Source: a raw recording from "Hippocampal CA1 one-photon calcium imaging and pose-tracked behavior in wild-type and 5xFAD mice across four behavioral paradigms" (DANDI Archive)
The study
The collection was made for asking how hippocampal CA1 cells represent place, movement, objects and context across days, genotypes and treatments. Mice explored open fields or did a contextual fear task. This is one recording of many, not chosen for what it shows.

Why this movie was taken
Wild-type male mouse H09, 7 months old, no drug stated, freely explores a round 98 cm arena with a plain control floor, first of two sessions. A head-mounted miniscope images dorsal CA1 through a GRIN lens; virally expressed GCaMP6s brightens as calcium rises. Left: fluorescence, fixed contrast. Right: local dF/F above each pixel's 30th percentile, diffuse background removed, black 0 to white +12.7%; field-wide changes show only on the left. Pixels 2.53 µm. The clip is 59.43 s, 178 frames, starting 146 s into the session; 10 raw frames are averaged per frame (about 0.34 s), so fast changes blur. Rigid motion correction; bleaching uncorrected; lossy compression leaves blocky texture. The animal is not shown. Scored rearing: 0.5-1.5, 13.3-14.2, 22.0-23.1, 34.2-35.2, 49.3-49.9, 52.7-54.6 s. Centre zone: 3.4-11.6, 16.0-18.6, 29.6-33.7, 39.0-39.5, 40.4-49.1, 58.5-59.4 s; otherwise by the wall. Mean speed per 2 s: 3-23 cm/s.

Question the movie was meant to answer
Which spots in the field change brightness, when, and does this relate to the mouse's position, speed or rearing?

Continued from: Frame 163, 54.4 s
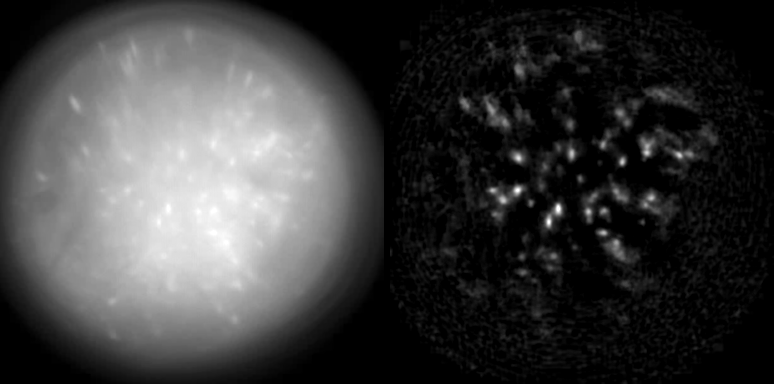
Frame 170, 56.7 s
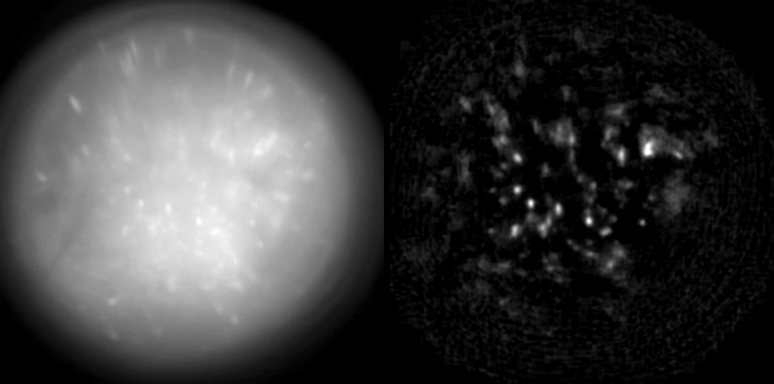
CA1 stays broadly active for about a second after the sixth rear ends (54.6 s), then thins as scattered co-activation gives way to staggered firing along the wall. The number of bright cells peaks near 55 s and falls by about a third by 56.4 s, though it stays above the quiet stretches earlier in the clip. A mid-left soma beside the earlier active group is faint at 54.4 s, very bright by 55.1 s and dimming by 56.4 s, consistent with a short train of bursts followed by calcium clearance. A blurrier cell above it flares from 54.7 s and fades within about a second. A lower-central soma is strong by 55.7 s and still active at 56.7 s, while a lower-left one emerges at 56.4 s.

The mid-field pair wanes unevenly, its lower member smearing into a streak. The upper-right source strengthens and stays bright in raw fluorescence too, suggesting sustained firing across the rear's end.

Neither a rear nor a zone crossing explains these later onsets; location or speed might. Raw haze drops about 4% as the rear ends, then climbs again by 56.7 s with soft upper patches, so neuropil, light collection or focus may colour part of the thinning.

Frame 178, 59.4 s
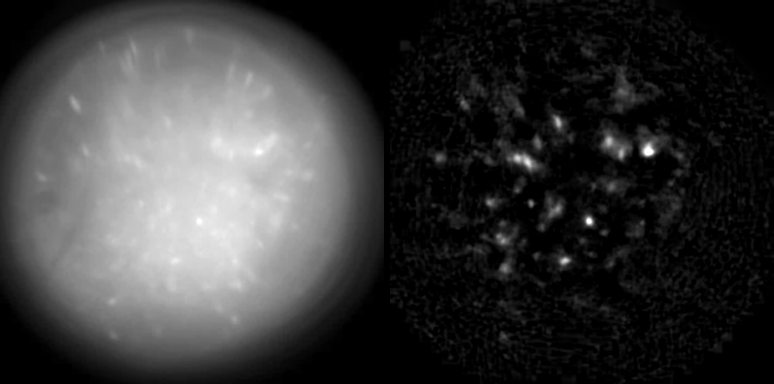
CA1 hands activity from the group of small mid-left and lower-left somata to a few separate cells as the mouse leaves the wall for the centre (58.5 s). That group dims from 57.1 s, as expected when bursts end and calcium clears. An upper-central soma is compact by 57.8 s, peaks near 58.1 s and then fades. The left-hand soma below it brightens at 58.1 s, and an elongated neighbour joins by 58.4 s and rivals it by 59.1 s. The lower-central soma dips by 57.8 s, then becomes very bright by 59.1 s, also in raw fluorescence, so it has probably resumed bursting. A soma below it rises from 58.4 s.

The upper-right source stays strong across the crossing, its soft surround shrinking to a compact core, perhaps through refocusing. Several onsets precede entry, so zone alone cannot trigger them.

Across the clip, staggered turnover fits place coding, but the mouse's path would be needed to test it. Individual somata show no consistent response to rearing, whereas raw haze brightened during five of the six rears and dropped as they ended.

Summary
CA1 pyramidal neurons combine CA3 and entorhinal input, while inhibition keeps firing sparse. GCaMP6s reports each cell's recent bursts as seconds-long brightening. Throughout the minute, active cells repeatedly gave way to others as the mouse explored. Two somata led at 0 s. An upper source, probably one or several blurred cells, was strongest from about 13.8 to 22 s and lingered faintly to near 30 s. One soma dominated at 25.5-28.9 s, a lower-left row took turns at 39-46 s, and an upper-central pair dominated at 47.3-50 s. By 59.4 s an upper-right source and a lower-central soma led.

The active set widened near 1-5, 14-19, 25-26, 47-51 and 54-55 s, and was thin near 9-12, 29-30 and 34-45 s. The whole raw field also brightened by several percent during most rears. Brief flares fading over one to two seconds fit bursts followed by calcium clearance, whereas long plateaus suggest renewed firing. Compact somata also clear in raw fluorescence are the safest evidence.

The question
Partly answered. The movie shows which cells change and when: the sets at 0, 20.8, 33.6, 47.0 and 59.4 s differ markedly.

Position: turnover continued within the centre (5-11 s, 41-49 s) and along the wall (24-29 s), so zone alone cannot explain it. Place coding fits the staggered order but is untested without the path.

Rearing: soma recruitment accompanied or followed the rears at 0.5, 13.3 and 52.7 s, but not the one at 34.2 s, and occurred without rearing at 46-47 s, so rearing is neither necessary nor sufficient for it. Raw haze, in contrast, averaged about 4% higher during rears than outside them, rose in five of six (not at 49.3 s), and fell within about a second of their end.

Speed: more cells tended to be bright in slow 2 s periods than in fast ones (correlation about -0.5), but the trend is borderline by shuffling and 30-36 s was slow without broadening. Single onsets cannot be matched to 2 s averages.

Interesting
1. The raw field brightens with rearing. Synchronous neuropil calcium is possible, since rearing goes with stronger high-frequency theta in rats [PMC10105745]. But the change scales with local brightness and static profiles tend to brighten too, so altered light collection as the head lifts is at least as likely. Another session of this mouse showed the same, while a different mouse did not. I am confident of the brightening, not of its cause. A calcium-independent red marker and a head tilt sensor would separate them.

2. Recruitment widened mostly when the mouse was slow or slowing, and the peak sometimes came about a second after a rear. Shared excitation or relaxed inhibition could recruit these cells. Confidence is low to moderate: the speed link was weaker in another session of this mouse and absent in a different mouse. Field-potential recording and a longer, frame-by-frame speed trace would test it.

3. Neighbouring somata were sometimes active together or in succession, as in the lower-central group at 33.6 s and the lower-left row at 39-46 s. Two-photon recordings of nearly a thousand cells per mouse found no local clustering of CA1 place fields [PMC12933062], so chance or scattered light is a strong alternative. Likewise, the soma dominant by the wall at 25.5-28.9 s and the right cell of the centre pair at 47.3-50 s lie only about 7 µm apart: one cell active in both zones, or two overlapping cells. Two-photon imaging, or source extraction compared with distance-matched shuffles, could decide.

